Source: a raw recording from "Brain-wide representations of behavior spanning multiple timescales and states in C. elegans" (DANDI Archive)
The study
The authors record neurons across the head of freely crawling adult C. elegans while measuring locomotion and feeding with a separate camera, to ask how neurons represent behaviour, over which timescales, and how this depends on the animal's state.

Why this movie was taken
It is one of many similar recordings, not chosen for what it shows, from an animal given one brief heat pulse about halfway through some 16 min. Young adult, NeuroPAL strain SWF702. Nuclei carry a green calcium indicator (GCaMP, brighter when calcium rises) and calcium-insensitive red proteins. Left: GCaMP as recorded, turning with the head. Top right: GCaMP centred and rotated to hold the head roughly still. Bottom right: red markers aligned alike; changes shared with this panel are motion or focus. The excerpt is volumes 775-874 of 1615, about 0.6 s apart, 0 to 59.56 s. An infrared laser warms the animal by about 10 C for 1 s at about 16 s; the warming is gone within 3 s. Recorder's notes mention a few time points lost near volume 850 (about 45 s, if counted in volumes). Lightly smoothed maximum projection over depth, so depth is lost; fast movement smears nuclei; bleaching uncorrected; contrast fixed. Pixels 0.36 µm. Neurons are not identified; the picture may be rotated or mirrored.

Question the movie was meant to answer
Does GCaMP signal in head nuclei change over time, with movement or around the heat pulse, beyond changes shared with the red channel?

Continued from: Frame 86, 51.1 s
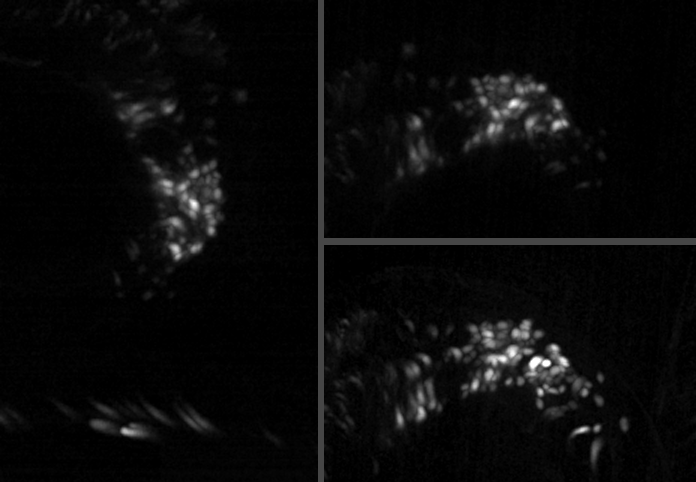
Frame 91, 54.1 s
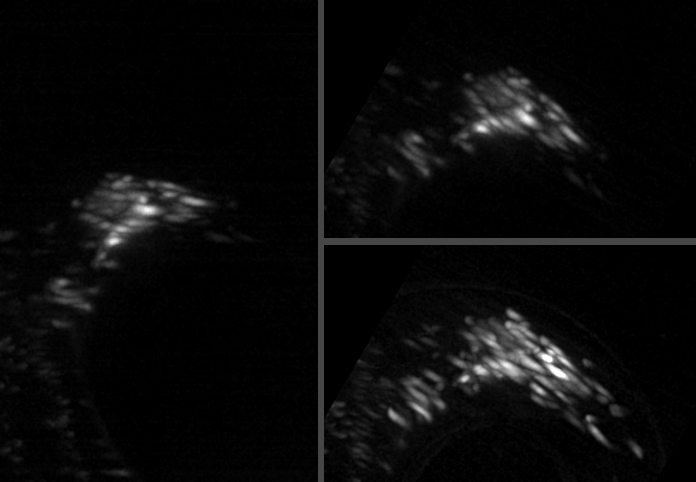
The worm backs out of its coil along a ventral curve, at a recorded 0.06 mm/s, with the reversal circuit in command. Head and neck swing well over a quarter turn, fastest before 52.3 s, away from the inside of a bend that stays ventral. By 54.1 s the head points roughly as the body behind the neck did at 51.1 s. Continued forward crawling into the turn should rotate it the other way.

Nuclei are sharpest at 52.3 to 53.5 s, and the nerve-ring gap opens in both channels. One GCaMP-bright nucleus in the ventral ganglia just behind that gap stands out from 51.7 s. A second farther back in the same row, in the place of the earlier neck-side nucleus, brightens steadily in GCaMP by about half between 51.1 and 53.5 s while its red changes little. It rose in the same way in the previous reversals, so a reversal-related calcium rise is now likely, although rolling could contribute. At 54.1 s head and neck smear in nearly the same direction in both channels, suggesting a whole-body shift or stage correction and hiding individual calcium signals.

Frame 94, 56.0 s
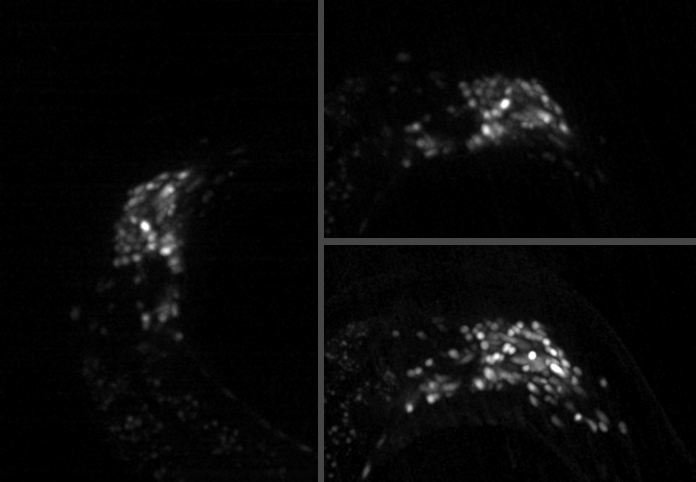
The worm keeps backing along its ventral curve until 56.0 s, when the recorded reversal ends. Its head swings roughly 45 degrees away from the inside of the bend, mostly by 55.3 s, and takes up about the direction the neck held at 54.1 s. The neck likewise turns toward the body's former line. Movement then nearly pauses by 56.0 s, as the reversal circuit lets go.

The ganglia rearrange between 54.7 and 55.3 s: the nerve-ring gap closes, the two brightest red nuclei separate, and a dark oval, possibly the pharynx's terminal bulb, opens behind the ganglia. These changes are shared by both channels where they can be compared, so the head has probably rolled.

The two GCaMP-bright nuclei persist. The anterior one now sits deeper among its neighbours, an effect of the roll; the neck-side one holds the brightness it gained during this reversal, as sustained reversal-related calcium would. A faint GCaMP spot without a red match lies on the dorsal side of the neck. It is probably the dorsal neck cell at its resting brightness, with no transient in this reversal.

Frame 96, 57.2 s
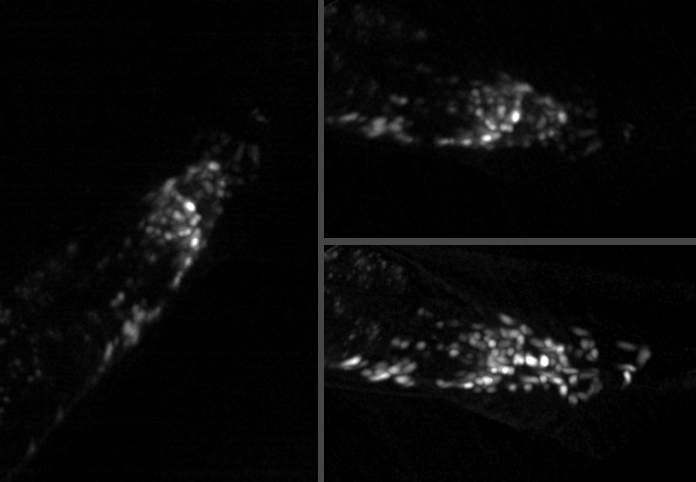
The worm has stopped backing and begins crawling forward out of its ventral curve, with command drive returning to the forward circuit; the near pause at 56.0 s was the switch. The neck swings about 35 degrees by 56.6 s, roughly into the head's former direction. The body behind it then follows: bent sharply away and smearing crosswise at 56.6 s, it lies almost in line with neck and head by 57.2 s. A bend passing from neck to body fits forward crawling. By 57.2 s neck and ventral-cord nuclei smear mainly along the body axis in both channels, consistent with propulsion.

The ventral-ganglion row lengthens as the bend opens, and the nerve-ring gap reopens at 56.6 s in both channels, then narrows. The two GCaMP-bright nuclei persist, the anterior one again bordering that gap, so its changed position at 56.0 s came from posture. The neck-side nucleus has not dimmed a second after backing ended, but in the earlier forward bout its GCaMP also fell only over several seconds, so this does not yet separate it from a reversal-related cell.

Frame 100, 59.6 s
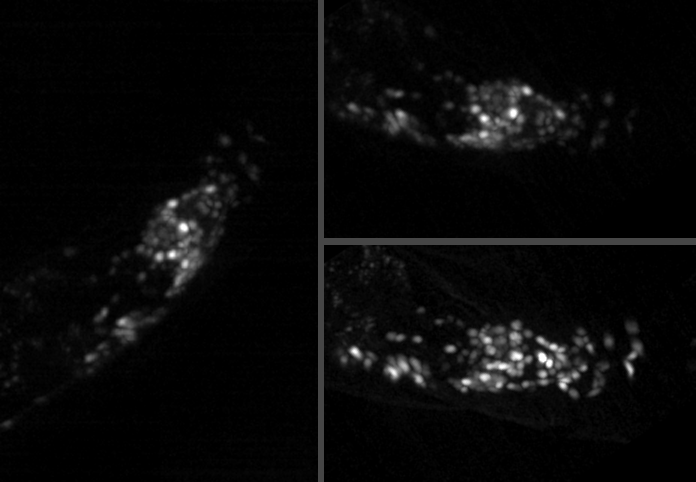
The worm crawls forward at a recorded 0.13 mm/s, the fastest of the clip, with bends passing from head to body as head motor neurons alternate dorsal and ventral drive. The head leads twice. By 57.8 s it swings about 30 degrees dorsally while the body lags, sweeping nose nuclei into arcs in both channels. Neck and body then swing into line by 58.4 s, smearing crosswise behind an already sharp head. By 59.0 s head and neck swing back ventrally while the body still holds the former line; it follows by 59.6 s, leaving a slight dorsal bend.

The nerve-ring gap widens, then narrows in both channels, as posture would cause. The anterior bright nucleus persists through both swings. The dorsal-edge nucleus doubles in GCaMP by 59.0 s with red steady, the third time it has brightened in forward movement and in a third posture, so forward-related calcium now explains it better than rolling. A weakly red nucleus on the neck side of the ganglia brightens with it, as in the omega turn. The neck-side ventral-ganglion nucleus again dims, by about a fifth. These exchanges happen in single cells, and no ganglion-wide calcium change accompanies forward movement.

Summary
Command neurons set forward crawling or reversal, and head motor neurons bend the neck by alternating dorsal and ventral drive; the locomotion record confirms what the passage of bends shows. The worm backed slowly at 0-3.6 s and 4.8-19.3 s, so the pulse at about 16 s fell within a reversal already under way. It lurched at 16.2-16.8 s, probably in response, but backing did not speed up overall and ended 3 s later. It crawled forward until about 25 s, backed at 25.3-30.7 and 31.3-35.5 s, paused, and then crept forward into a ventral turn that closed into an omega-like coil at 42.1-46.3 s. After tracking was disrupted (about 46-50.5 s), it backed out until 56.0 s and crawled forward, fastest of all, to the end. Through these changes the ganglia showed no shared calcium surge. Instead a few nuclei changed individually: one dimmed in forward bouts and recovered in reversals, while one or two did the opposite.

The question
Yes, in single nuclei. Most pattern changes are shared with red, but several are not. The dorsal neck cell rose about sevenfold above its pre-pulse level at 24.1-24.7 s and decayed by about 36 s, with red near background. The dorsal-edge nucleus doubled in GCaMP at 22.3-25.3, 44.5-45.7 and 58.4-59.6 s, all in forward movement, with red steady. The neck-side ventral-ganglion nucleus fell by about 40 percent in the forward bout to 25.3 s and in the omega turn, and by a fifth at the end, and recovered in reversals. Around the heat, GCaMP fell by about a fifth relative to red at 16.2-16.8 s and recovered by about 19 s; other heated worms show this too, and warming of the indicator is the likeliest cause. One weakly red nucleus beside the brightest one lit up from about 18 to 26 s, a possible heat response. Rolling and overlap in the projection still limit each case. Deciding needs identified nuclei and GCaMP/red ratios from the full volumes.

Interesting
1. The dorsal neck cell fired once, about 8 s after the pulse and 1.2 s before a reversal. It stayed faint through an earlier dorsal bend and other reversals, so neither bending nor backing alone explains it. A similar cell fired about 6 s after heat in one other worm, but not visibly in two more. I am fairly sure of the calcium rise, unsure of its cause. Identify it by NeuroPAL and compare its timing across heated and unheated animals.

2. The dorsal-edge and neck-side ventral-ganglion nuclei behave like opposite halves of a forward-reversal pair. RID, in the dorsal head ganglion, is more active in forward movement [PMC5120884], so the first could be RID; that is a guess. Confidence in the opposed pattern is moderate, with only three forward bouts. Identify both and correlate their GCaMP/red ratios with velocity across the whole recording.

3. The nucleus that lit up within about 2 s of the pulse stayed bright for some 8 s, outlasting the warming. It may hold a memory of the heat, or mark the switch out of reversal. Confidence is low. Compare it across repeated pulses and across spontaneous ends of reversals.

